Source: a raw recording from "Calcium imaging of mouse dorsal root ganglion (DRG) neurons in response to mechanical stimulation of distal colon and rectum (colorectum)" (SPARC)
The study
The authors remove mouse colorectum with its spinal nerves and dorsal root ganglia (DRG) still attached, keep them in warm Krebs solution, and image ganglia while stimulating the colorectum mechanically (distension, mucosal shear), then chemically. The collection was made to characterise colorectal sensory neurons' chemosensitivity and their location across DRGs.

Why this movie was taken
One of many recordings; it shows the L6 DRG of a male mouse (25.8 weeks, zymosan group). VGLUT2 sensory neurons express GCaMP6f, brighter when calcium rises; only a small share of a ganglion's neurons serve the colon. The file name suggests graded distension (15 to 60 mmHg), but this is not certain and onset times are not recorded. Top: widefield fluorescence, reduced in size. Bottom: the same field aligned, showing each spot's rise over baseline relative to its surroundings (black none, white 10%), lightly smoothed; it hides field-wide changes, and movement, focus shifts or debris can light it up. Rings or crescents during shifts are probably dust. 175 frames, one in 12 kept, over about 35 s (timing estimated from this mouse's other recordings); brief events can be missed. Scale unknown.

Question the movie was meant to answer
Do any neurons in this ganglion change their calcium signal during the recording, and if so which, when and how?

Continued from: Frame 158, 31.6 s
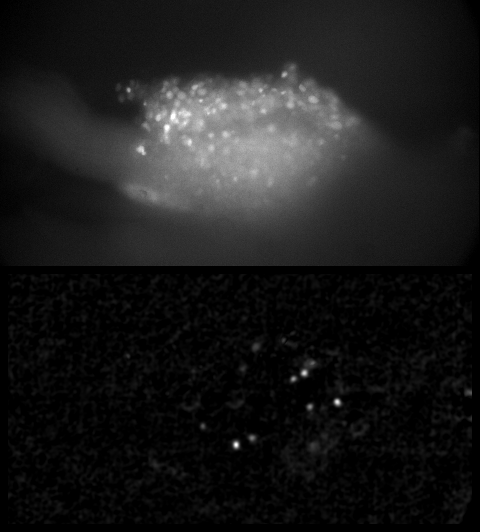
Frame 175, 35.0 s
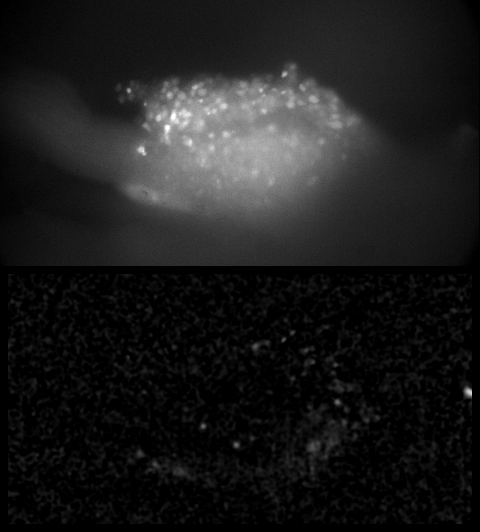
Most stimulus-linked neurons are clearing their calcium for the fourth time after the ganglion moves back, so their spiking has probably stopped or slowed sharply. The flank haze marks that return by 32.2 s. The deeper soma toward the tapered end falls to less than half by 33.4 s but then holds a remnant to 35.0 s. The soma just below the margin briefly brightens at 32.2 s before fading, so its earlier dimming was not simply steady adaptation; a last burst or refocusing could explain this.

The deep neurons do not follow the return. The second deep neuron stays clearly raised until 34.4 s, and its neighbour falls by 33.2 s then rises again to a smaller peak near 34.4 s, which needs fresh spikes. The original deep neuron, which reappeared about a second before the return, keeps climbing to a peak around 33.6 to 34.0 s. An off-response is therefore unlikely; ongoing discharge fits better.

No fifth shift comes by 35.0 s, although the rhythm predicted one near 34 s. Four episodes of about 5 s match the published protocol for this preparation, 5 s steps of 15, 30, 45 and 60 mmHg [PMC6513768], but without a pressure record this remains inference.

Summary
An L6 ganglion holds somata whose peripheral branches serve many targets, only some in the colorectum. Spikes arriving from an ending can invade the soma and open calcium channels, which GCaMP6f reports. Here most somata showed no detectable change, while about a dozen did, in two groups. One follows the tissue. The ganglion shifted four times (about 7.6, 14.2, 20.5 and 27.2 s), by less than a soma width, and stayed displaced for nearly 5 s each time. Two margin neurons and two brief onset responders joined a sustained broad patch in the first episode; a deeper tapered-end soma joined the patch in the second; its neighbour and one former onset responder sustained the third; the other onset responder became intense in the fourth. Most of these cleared their calcium within one to two seconds of the return. The other group fires on its own schedule: a tapered-end neuron at 4.4 s, two deep neurons, and a margin neuron bursting seven times. In this preparation distension has been given as 5 s steps of 15, 30, 45 and 60 mmHg [PMC6513768], which matches the rhythm, and another recording of this ganglion shows four similar plateaus. A third shows none, and no pressure record confirms the stimulus.

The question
Partly answered: yes, some neurons change, but the stimulus is inferred. The deeper tapered-end soma responded clearly in episodes two to four (18.9, 25.3 and 31.6 s frames). Its neighbour and a soma nearer the margin joined for episodes three and four. The broad patch, probably two overlapping neurons, was active from 8 s. Two margin neurons were strong at 7.8 to 9.9 s, and a soma below the margin at 8.0 s briefly, weakly at 21 to 22.7 s and intensely at 28.0 to 32.2 s. The deep neuron near the trunk rose at 5.8 s, declined from 10.5 s with small later bursts, and returned from 31.2 s; a separate second deep neuron rose from 26.6 s. Margin pairs and flank haze, present at 0.0 and 35.0 s, reflect displacement. Focus change makes amplitudes and faint responders uncertain.

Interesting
1. Different neurons enter at different episodes. The deeper tapered-end soma is nearly silent in the first, then almost equally strong in the next three (18.9, 25.3, 28.0 s); the soma below the margin is strongest only in the fourth. High-threshold afferents, which respond from 30 mmHg up [PMC6513768], would look like this if pressure rises in order; sensitisation by repetition is the rival. Fairly sure of the pattern, unsure of the cause. Test: randomised steps with a synchronised pressure trace.

2. One margin neuron bursts at 1.8, 6.0, 15.9, 17.5, 22.3, 26.1 and 27.6 s, before, during and between shifts, each burst halving in about 0.4 to 0.8 s. The deep neurons also rise without a shift. In a shear recording of the same ganglion, the deep neuron near the trunk and this margin neuron are already active before the tissue first moves. They are probably spontaneously active, perhaps promoted by zymosan, or serve another target. Sure of the timing, unsure of the cause. Test: long unstimulated recordings, zymosan against vehicle, and cutting the colorectal branch.

3. Two somata answer the first shift with an onset transient only (8.0 to 8.2 s), yet one sustains its response in the third and both do in the fourth. Stronger stretch may convert a phasic discharge into a tonic one. Moderately sure, since focus shifts at the same moment. Test: slow against fast ramps to each pressure, full-rate imaging with focus correction, and single-fibre recording.

